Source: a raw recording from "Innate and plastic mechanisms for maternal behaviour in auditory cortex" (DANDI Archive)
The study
The authors image calcium in excitatory or inhibitory neurons of the auditory cortex of female mice (mothers, pup-naive virgins, virgins co-housed with a mother and litter) while playing pure tones, pup distress calls, or calls with altered intervals between syllables. They ask how much of the cortex's sensitivity to pup calls is innate and how experience with pups and oxytocin shape it.

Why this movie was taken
It is one of the pure-tone recordings (half-octave steps) from a lactating mother, mouse M001 (C57BL/6), left auditory cortex in vivo. One grey panel shows a calcium indicator (type not recorded) in excitatory neurons; a cell brightens as calcium rises with firing. Sound times are not stored, so brightening cannot be matched to a tone. The clip is 232 frames, about 0.26 s apart, 0 to 59.14 s, cut from raw frames 1152-1385 of 1450. Each frame is a centred running mean of 3 raw frames (0.8 s), which blurs fast changes, with 0.6 px smoothing, fixed contrast (gamma 0.7) and 1.5-fold enlargement. Motion and bleaching are not corrected. Scale is not recorded; the picture may be rotated or mirrored. The excerpt was not chosen for its content and may be uneventful.

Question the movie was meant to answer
Which excitatory neurons, if any, change in brightness during a pure-tone session, when, and by how much?

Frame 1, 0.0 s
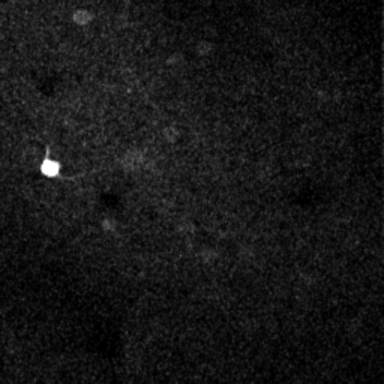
Excitatory neurons of the mother's left auditory cortex are at work here, in a living mouse. They receive sound-driven input from the thalamus and from cortical neighbours. When one fires, calcium enters through voltage-gated channels and binds the indicator, which brightens; pumps and exchangers clear the calcium within a fraction of a second, but the indicator dims more slowly, over about half a second after one spike with GCaMP6s [PMC6664352] and longer when spikes summate. Each neuron typically prefers some tone frequencies, and in other recordings a sound drives strong firing in under 5% of auditory cortical neurons at once [PMC2214813]. The tone session asks which cells respond; without sound times, we can only see when calcium rises.

At this moment most of the population looks quiet. A handful of somata stand barely above the surrounding neuropil, the mesh of axons and dendrites, and some are faint rings, as expected when indicator fills the cytoplasm but is kept out of the nucleus. One neuron is strikingly bright, its whole soma filled and two thin neurites visible leaving it. It may be firing hard, but it may equally be overloaded with indicator, with chronically high calcium, and one frame cannot separate these. Its soma is at the display ceiling, so further rises there would be hidden; its neurites may be more telling. The dark gaps are probably blood vessels or unlabelled cells.

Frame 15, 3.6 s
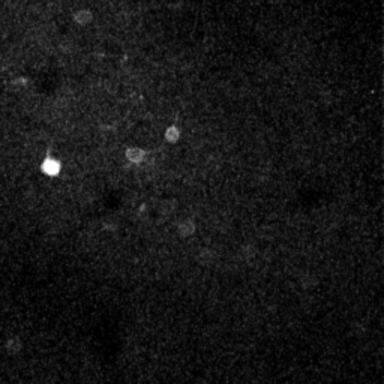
Individual excitatory neurons are firing in brief bouts against a quiet population. A small neuron, which I will call the neighbour, rises about sixfold by 1.3 s, a clear ring with a neurite, then loses roughly two thirds of its brightness by 3.1 s. That fits a short burst of spikes: calcium enters quickly and the signal decays more slowly. By 3.6 s it is brightening again, and the middle neuron, between it and the persistently bright cell, has just begun to rise, turning from a diffuse patch into a ring with its own process. The near-coincidence could reflect shared sound-driven input or spontaneous activity; it does not show that they are connected.

Two thin structures, one near the dark gap and a short pair of points beside the gap farther up, light up for about a second around 3.2 s, probably calcium in dendrites or axons. The bright cell's soma stays at the display ceiling while its sideways neurite disappears and its upright one dims by half between about 1.5 and 3 s. Resting somata and the dark gaps stay put, so falling calcium in the processes explains this better than a focus shift; the saturated soma would hide its own fall.

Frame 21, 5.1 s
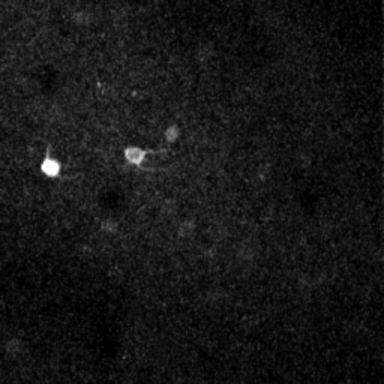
The middle neuron is now firing harder while its neighbour ends a second burst. The neighbour peaks again at 3.8 s, nearly as high as before, and is fading by 5.1 s as its process vanishes. The middle neuron climbs steadily for two seconds to about seven times its starting brightness and gains two fine neurites. A climb this slow suggests several bursts or sustained spiking rather than one volley. The persistently bright cell's sideways neurite returns near 4 s, probably with another rise in calcium that the saturated soma cannot show.

The neighbour's ring fills in as it fades, just as it did after its first burst at 1.3 s. Calcium reaches the cytoplasm first, so the rim leads; if some indicator is in the nucleus, its slower signal would then fill the centre. A change of depth could also turn a ring into a disc, but somata that stay at rest hold their brightness, so depth movement can be only a small part of this. Two small points that appear nearby may be processes cut across.

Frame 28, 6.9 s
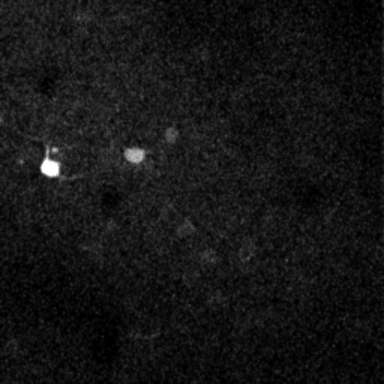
The middle neuron reaches the top of its burst and begins to recover. Its ring is brightest at 5.6 s, about tenfold above where it started, then loses a third of its brightness by 6.4 s while its neurites fade. Its centre fills to match its rim over the same second, the sequence already seen in the neighbour, which suits a nuclear signal lagging behind the cytoplasm. The neighbour keeps fading toward rest.

The persistently bright cell probably fires again: between 5.9 and 6.7 s its upright neurite nearly triples in brightness and thin branches light up around it, although the soma is already at the display ceiling. A compact spot beside the upright neurite appears at the same time with a thin sideways process. It may belong to this cell or to another neuron whose process passes here. The field also slips sideways by a small fraction of a soma, so slight movement accompanies these events, but a shift large enough to reveal all this should change the resting somata too, and they look much the same.

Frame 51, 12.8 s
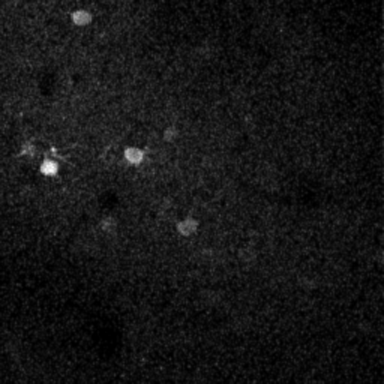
One excitatory neuron near the edge of the field fires a strong burst. It rises more than tenfold between 8.9 and 9.7 s, a bright ring with a process, then dims over several seconds with small shoulders, so some firing probably continues. The middle neuron is already falling as this cell rises and the resting somata do not change, so this is the cell's own calcium. Its centre fills by 10.8 s, as in the other cells' bursts.

The middle neuron fires twice more, peaking near 9.0 s and again, lower, at 12.3 s, each time before its previous signal has cleared; repeated bursts thus hold its calcium up for seconds. The neuron beyond the dark gap gives a small rise at 8.4 s. The persistently bright cell's branches light again near 8.5 s and are dim by 10 s; from about 10.5 s its soma leaves the display ceiling and fades, so its brightness was at least partly activity rather than fixed indicator load. At 12.8 s, while it is still fading, a thin process beside it brightens together with a soma alongside and the neuron beyond the gap. These three are starting a new event that the bright cell does not share.

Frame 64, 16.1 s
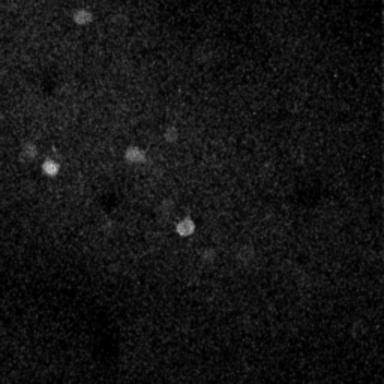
Several excitatory neurons rise together near 13 s. The neuron beyond the dark gap climbs about eightfold between 12.7 and 13.3 s, when a long process appears, followed by another on its other side at 13.8 s. A small soma alongside the persistently bright cell rises over the same half-second, and so does the compact spot beside that cell with its thin sideways process. The edge neuron shows a small bump at 13.3 s on its slow decline. Shared input, perhaps a tone, could drive such a group, but spontaneous network activity would look the same.

The persistently bright soma fades throughout, so the spot and its process probably belong to another neuron passing by. The middle neuron also declines after its last burst. These opposite courses rule out a field-wide brightening, and resting somata give no sign of a depth shift. The beyond-gap neuron falls to about half its peak by 15.4 s, then gives a small second rise at 16.1 s, which is why it still looks bright; its processes fade well before its soma.

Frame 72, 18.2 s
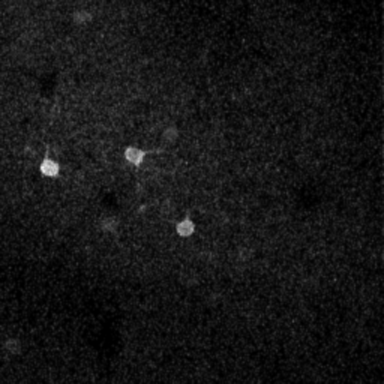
Three excitatory neurons begin a burst together. Until about 17.4 s the persistently bright cell, the middle neuron and the neuron beyond the dark gap are all fading, as their earlier calcium signals decay. Between 17.7 and 18.2 s all three turn upward within a few tenths of a second: the middle neuron regains its ring and a sideways process, the bright cell's soma and upright neurite brighten steeply, and the neuron beyond the gap recovers. A small structure near the dark gap lights up just before. Shared input, from a sound or from the local network, is the likeliest cause of such timing, though the averaging of frames hides any short lags.

The edge neuron and the soma alongside the bright cell keep fading through the same half-second and the resting somata do not change, so a shift in depth would not explain the joint rise. The bright cell had lost about three quarters of its brightness by 17.4 s, so its earlier glow was largely raised calcium rather than heavy indicator loading.

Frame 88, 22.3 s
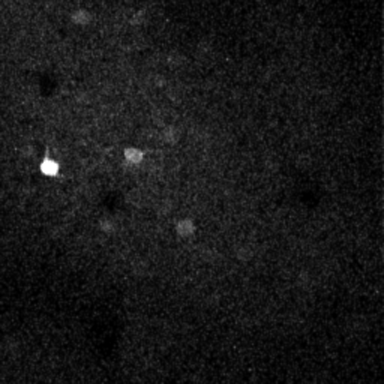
The persistently bright neuron completes a strong burst. Its soma reaches the display ceiling by about 19 s and its long fine processes stay lit until 19.7 s, then lose nearly two thirds of their signal within a second. The soma stays saturated to 22.3 s, so its own decline may have begun unseen; that the processes fade first fits faster calcium kinetics in dendrites than in somata, as measured in other cortical neurons [PMC6974354].

The middle neuron peaks at 18.7 s and the neuron beyond the dark gap at 18.4 s, completing the shared burst; both then decay, and the middle neuron's centre fills as it does. A second, smaller round follows near 21 s: the edge neuron more than triples at 21.0 s and the middle neuron rises again at 21.5 s, while the neuron beyond the gap briefly stops declining. That neuron's slow fade to a diffuse disc has a time constant near four seconds, long for one burst and so probably prolonged by further spikes.

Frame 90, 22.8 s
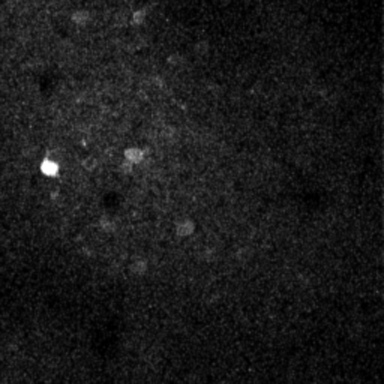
The whole neuropil surges. Between 22.0 and 22.8 s the mesh of axons and dendrites brightens by about 40% across nearly the entire field, the largest field-wide change so far. In visual cortex, the neuropil calcium signal reflects the pooled activity of many axons and dendrites and rises coherently over hundreds of micrometres [PMC5519560], so a broad wave of input has probably reached this patch of cortex. Small points scattered through the neuropil light up with it, as does a soma near the far edge, which goes from invisible to clear in half a second; a faint ring emerges between the persistently bright cell and the middle neuron, and another soma past the dark gap.

The cells that fired a few seconds ago do not join: the middle neuron and the one beyond the gap keep declining, and the bright soma begins to dim slightly. A tone could cause the surge, but so could arousal or a body movement, which often come together in awake mice. A small depth shift may accompany it, yet the dark gap stays dark and a shift alone should not lift the neuropil everywhere.

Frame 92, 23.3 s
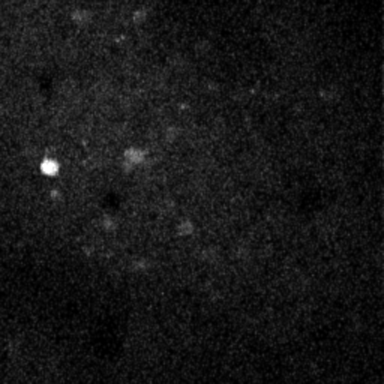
The neuropil surge is already fading: by 23.3 s it has lost more than half of its rise, about half a second after its peak. A quick fall like this suits a single volley of input to many axons and dendrites. The soma near the far edge that rose with the surge now declines more slowly, as a cell body should after a short burst. A small body below the persistently bright cell peaks only now, as do two points near the far edge, so not every element fired at the same instant or cleared at the same rate. The faint ring between the bright cell and the middle neuron fades from clear outline to a weak patch.

The middle neuron loses its crisp edge and dims, and the neuron beyond the dark gap weakens, continuing declines that began before the surge. The texture of the field changes more than usual here, so a small movement, perhaps a twitch, may blur the outlines. It cannot be the whole story, because some cells rise while others fall and the timing differs from cell to cell.

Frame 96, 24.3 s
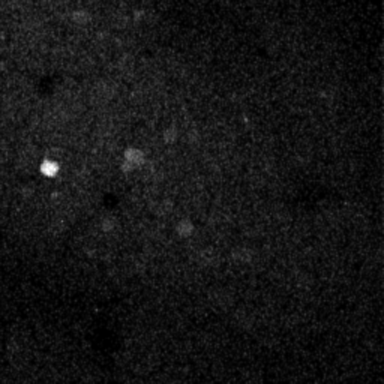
The surge is over: the neuropil has returned to its earlier level by 24.3 s, and what remains is the slower decay of individual somata. The soma near the far edge has lost more than half of its rise, and the small body below the persistently bright cell fades too. None of the larger neurons shows a new burst. The middle neuron becomes smoother and dimmer, with the lobe beneath it more distinct, which favours a neighbouring cell or thick process lying against its soma; the neuron beyond the dark gap keeps declining.

The bright cell's soma slips below the display ceiling as its upright neurite disappears. Its processes had already faded, so this is probably the visible part of a calcium decline that saturation had hidden. The dark gap looks rounder and sharper now that the neuropil around it is quieter, which need not mean that the tissue has moved.

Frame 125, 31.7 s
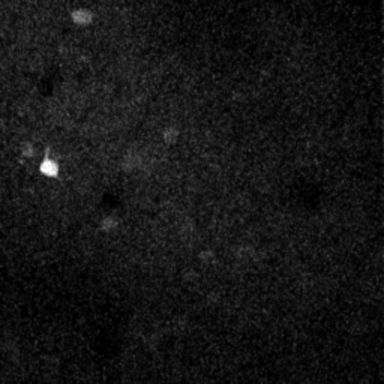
The persistently bright neuron fires a strong burst. From 24.3 to 29.2 s its soma fades smoothly to a small, dim disc, with a time constant near three seconds. Between 29.4 and 30.5 s it rises more than threefold, part of the soma reaching the display ceiling again, while its upright neurite and several long branches light up. The edge neuron rises about sevenfold too and leads by roughly a third of a second. Resting somata and the dark gap hardly change across that jump, so a depth shift does not explain it. By 31.7 s the branches have lost two thirds of their signal while the soma is only slightly dimmer, as expected if thin processes clear calcium faster than a large soma, although the ceiling hides part of the soma's course.

The edge neuron begins as a ring and fills in while it decays, again the pattern of a slower nuclear signal. The soma alongside the bright cell starts to brighten from about 31 s, as that cell's branches fade. The middle neuron fades throughout without recovering. Shared sound input could drive both main cells, but the tone is unknown.

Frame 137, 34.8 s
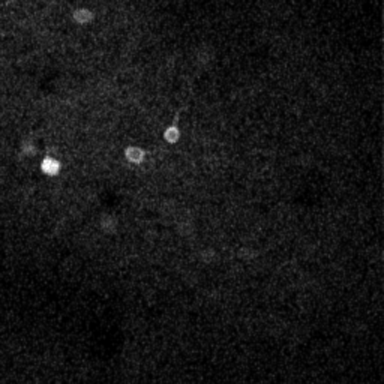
Two excitatory neurons fire separate bursts, one after the other. The middle neuron stays a diffuse patch until 33.8 s, then rises about sevenfold to a bright ring by 34.5 s. Its neighbour, still a dim disc then, follows by 34.8 s as a sharp ring with a process and is still climbing. Calcium entering the cytoplasm would light up the soma around the nucleus and fill the process. The cell past the dark gap, the gap itself and the resting somata change little across these jumps, so one depth shift explains them poorly. The lag of about 0.6 s between the two cells is long for cortical response latencies to one tone, so different sounds or spontaneous firing seem likelier.

Before this the persistently bright cell rises a little again near 33 s on its way down, with a brief glow in its branches, and the compact spot beside it lights up at 33.8 s with its thin sideways process. The soma alongside, which began to brighten near 31 s, peaks at about 32 s. Firing is thus passing through several cells in turn rather than arriving as one population volley.

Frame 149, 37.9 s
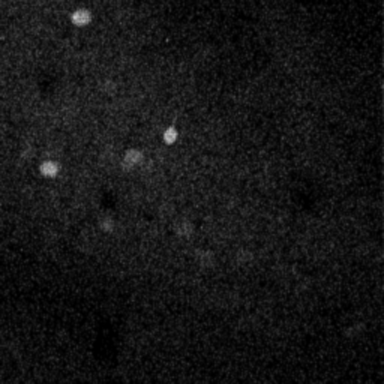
The neighbour and middle neuron now fade slowly after their rapid rises, as calcium signals do after bursts, which supports firing. The neighbour peaks near 35.4 s, about elevenfold above rest, when a second, finer process extends from its soma; that process is gone by 36.4 s, while the soma decays with a time constant of three to four seconds and a slight renewed rise near 37.5 s. The middle neuron's ring dips, re-forms with a process near 36 s and sinks to a diffuse patch by 37.9 s, probably a second, smaller burst.

The edge neuron joins with a new burst of its own, tripling between 34.7 and 35.5 s, and then holds a plateau to the end of the interval, as expected if firing continues. The soma alongside the persistently bright cell rises again at 35.3 s. The bright cell slips below the display ceiling without a new burst.

Both rings fill in during the decay, as after earlier bursts in other cells, so calcium signal lingering in the nucleus is the likelier cause. The neighbour's soma also narrows and the field wavers sideways, so slight movement may add to it.

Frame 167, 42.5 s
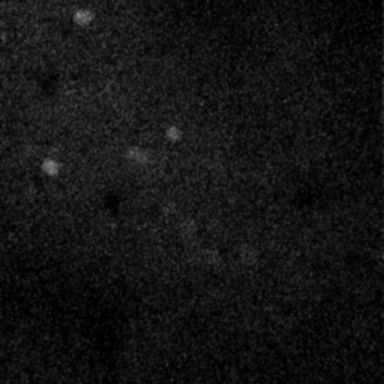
The excitatory neurons enter a quieter stretch, with calcium signals still falling after the bursts near 30 and 35 s. The neighbour dims steadily and its process is lost by about 40.2 s while the soma remains visible, again thin process before large soma. The edge neuron ends its plateau and loses most of its brightness by 40.2 s, then gives a small renewed rise at about 42.2 s, the only new event here among the main cells. The middle neuron's faint ring at 41.7 s is too brief and weak to call a response.

The persistently bright neuron fades to a modest disc without branches. This is its third long decline, so its brightness follows activity rather than heavy indicator loading or chronically high calcium. These fades have time constants of two to four seconds, longer than a single spike should leave behind; a slow indicator, summed bursts or tailing-off firing would all do this. The soma just past the dark gap also vanishes near 40 s, so a small focus change may contribute, but the resting somata hold their brightness.

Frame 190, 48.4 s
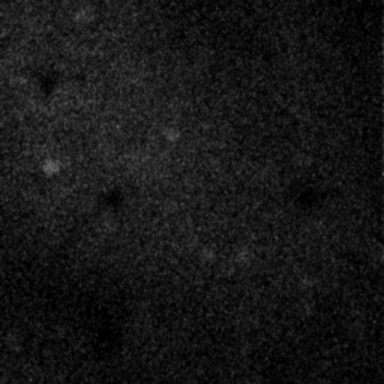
The somata are quiet, and then the neuropil stirs. No excitatory neuron fires a convincing burst: the edge neuron's small rise has decayed by about 45 s, and the neighbour has levelled off by then at about the brightness it had before its burst near 35 s, as expected once calcium has cleared. The persistently bright neuron dims until about 44 s and then holds level as a soft disc without branches. That plateau is probably its resting indicator signal, about a tenth of its brightest level or less, which rules out chronically high calcium as the main reason for its earlier glow. The middle neuron's weak return at 45.6-46.3 s is only a diffuse patch.

From about 47.8 s the neuropil brightens, by about a fifth at 48.4 s, and mostly on the side of the field where the bright cell lies. Axons and dendrites there are probably receiving a wave of input that has not yet driven the large somata. The rise is smaller and more local than the field-wide surge near 22.8 s. The pattern of faint structures differs a little from earlier, so a slight focus change is possible.

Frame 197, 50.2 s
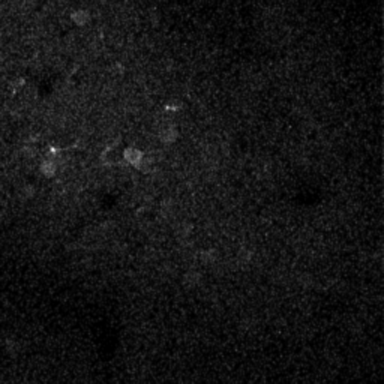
The neuropil wave subsides and thin processes light up one after another, followed by the middle neuron. A short pair of points beside the upper dark gap peaks at 48.9 s; paired points above the neighbour are bright from 49.2 s on; a small structure near the lower gap peaks near 49.7 s. The first and last of these also lit together just before the middle neuron's first rise near 3.3 s, so they are probably recurrently active axons or dendrites rather than structures drifting into view once.

The middle neuron, lost in the neuropil until 49.2 s, becomes a bright ring by 50.2 s with a curved process alongside. The rise is real but much smaller than its earlier bursts, so probably a few spikes. Beside the persistently bright neuron, the compact spot and its thin sideways branch light up from 49.7 s while that soma stays at its resting level. The same spot lit near 13 s with the soma falling, so it is better read as another neuron's process, though local dendritic calcium remains possible. The field wavers slightly sideways, less than a soma's width, so small movement may blur outlines.

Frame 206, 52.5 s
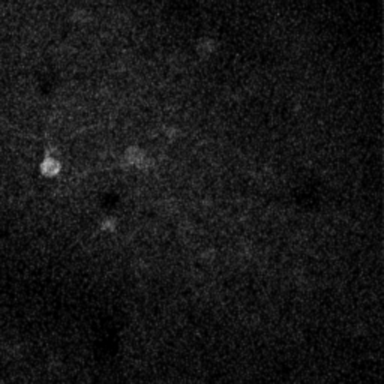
The persistently bright neuron fires again, from its quietest baseline. Its soma stays a modest disc until 51.7 s, then rises about fourfold within a second: a bright ring with an upright neurite by 52.2 s, brighter by 52.5 s, with faint long branches reaching out on either side. This repeats the soma-plus-branches pattern near 18.9 and 30.5 s, as expected if spikes let calcium into the whole cell, and here the soma stays below the display ceiling, so the rise can be seen in full. The ring shows cytoplasm leading the nucleus.

The soma just past the dark gap and another farther off rise in the same half-second, and the neuropil brightens slightly. Shared input would drive all three; a small depth shift could also help reveal them, but resting somata do not change. Before this, the middle neuron decays from its small rise by 51.5 s and the paired points fade by 51.2 s, a quick decay after brief activity. The spot above the bright neuron also fades, before that cell fires, which keeps it separate from the soma's own burst.

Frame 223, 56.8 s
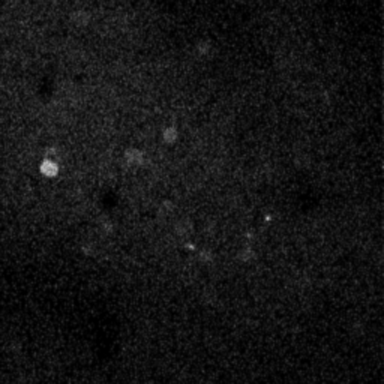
The persistently bright neuron fires a second burst before the first has cleared. Its long branches fade by 53.8 s, then its soma fills in and falls by about a quarter to 54.8 s. Branches and upright neurite brighten again near 55.5 s and the soma climbs by more than half to a higher peak at 56.1 s before falling again. In the first burst the branches again fade before the soma, here with the soma off the display ceiling.

The soma past the dark gap and the one farther off also peak twice, near 53.0 s and 55.4 s, close to the bright cell's two bursts. That suggests shared drive, though a brief focus dip near 54.6 s could deepen the trough between them. The compact spot beside the upright neurite peaks at 53.8 s with its sideways branch, in that trough and together with a weak rise in the middle neuron, so it again follows its own timing and probably belongs to a passing process.

Small points farther off rise together from 55.8 s and peak at 56.8 s, probably calcium in thin axons or dendrites. The neighbour brightens only slightly.

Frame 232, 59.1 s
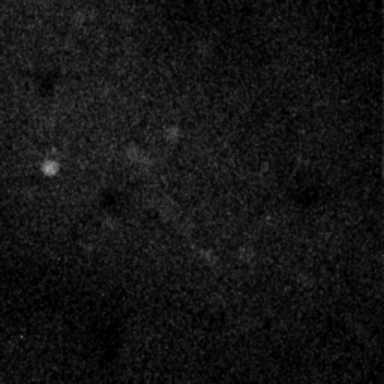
The population falls quiet again and no excitatory neuron shows a new burst. The persistently bright neuron is decaying after its second burst at 56.1 s: its soma is down to about half of that peak by 58 s and then slows toward a level still above its rest, while its upright neurite fades to a trace. Firing that has eased, letting pumps and exchangers lower calcium, explains this. Its centre is now brighter than its rim, as after earlier bursts, which also makes the edge look soft.

The small points farther off fade together, to about half by 57.8 s and close to background by 58.6 s, a faster course than the soma's and typical of thin processes after brief activity. The middle neuron and the neighbour sink back to their resting patches, and the soma past the dark gap fades. The field's texture changes slightly at the very end, so a small movement may blur the outlines.

Over the minute, the bright neuron's bursts near 18.5, 30, 52.5 and 56 s join those of at least five other neurons. Without motion correction and sound times, neither their exact size nor any tone preference can be read.

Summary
Excitatory neurons of auditory cortex integrate thalamic and local input under inhibition. When they spike, calcium enters and the indicator brightens; pumps and exchangers then clear it and the indicator dims more slowly. In this mother's cortex firing looked sparse but not rare: at least six neurons gave clear calcium transients, each rising in about a second or less (the middle neuron's first climb took two) and mostly decaying over two to four, at different times, while somata that stayed at rest hardly changed. The neighbour fired at 1.3, 3.8 and 35.4 s; the middle neuron at 5.6, 9.0, 12.3, 18.7, 21.5 and about 34.5-36 s; the edge neuron at 9.7, 21.0, 30.2 and 35.5 s. The neuron beyond the dark gap and a soma alongside the brightest cell rose together near 13 s. The brightest neuron began at the display ceiling and burst again near 18.5, 30, 52.5 and 56 s, resting at a tenth of its peak or less in between. At 22.8 s the neuropil across nearly the whole field brightened by about 40% and recovered within two seconds; a weaker, one-sided wave came at 48.4 s. A quieter stretch ran from about 38 to 48 s, and the field was quiet again at 59.1 s. Small movement was present throughout but does not account for the main transients.

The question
The movie answers which neurons change and when, and roughly by how much. Above resting signal and with neuropil subtracted, the edge and neighbour neurons rose more than tenfold at their largest, the middle neuron about tenfold, the neuron beyond the gap and the soma alongside the brightest cell about eightfold. The brightest neuron rose fourfold at 52.5 s and by an unknown larger amount when saturated. These sizes are approximate, because dim pixels are clipped by the display, resting levels are low and some focus change remains. Some onsets coincide, notably near 13, 18 and 52 s, which suggests shared input. No change can be assigned to a tone, nor even called sound-driven.

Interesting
1. The brightest neuron's branches fade before its soma, by about two thirds within roughly a second. In other cortical neurons calcium signals are likewise faster in dendrites than in somata [PMC6974354]. Fairly sure of the order, since the 52.5 s burst shows it without saturation; less of the cause. Fast volumetric imaging with a calcium-insensitive second fluorophore would test it.

2. Most bursts in the other neurons begin as a ring that fills to a disc within about a second, at different times in different cells. That argues for a nuclear signal lagging behind the cytoplasm rather than a moving focal plane. Moderately sure; a nucleus-excluded indicator or a nuclear marker would decide.

3. The neuropil surge at 22.8 s reached nearly the whole field, yet the large active somata did not join. Pooled axons and dendrites carry such signals in other cortex [PMC5519560]; a sound, arousal or a body movement could be the trigger. Low confidence in any one. Logged tones with pupil and movement tracking would separate them.

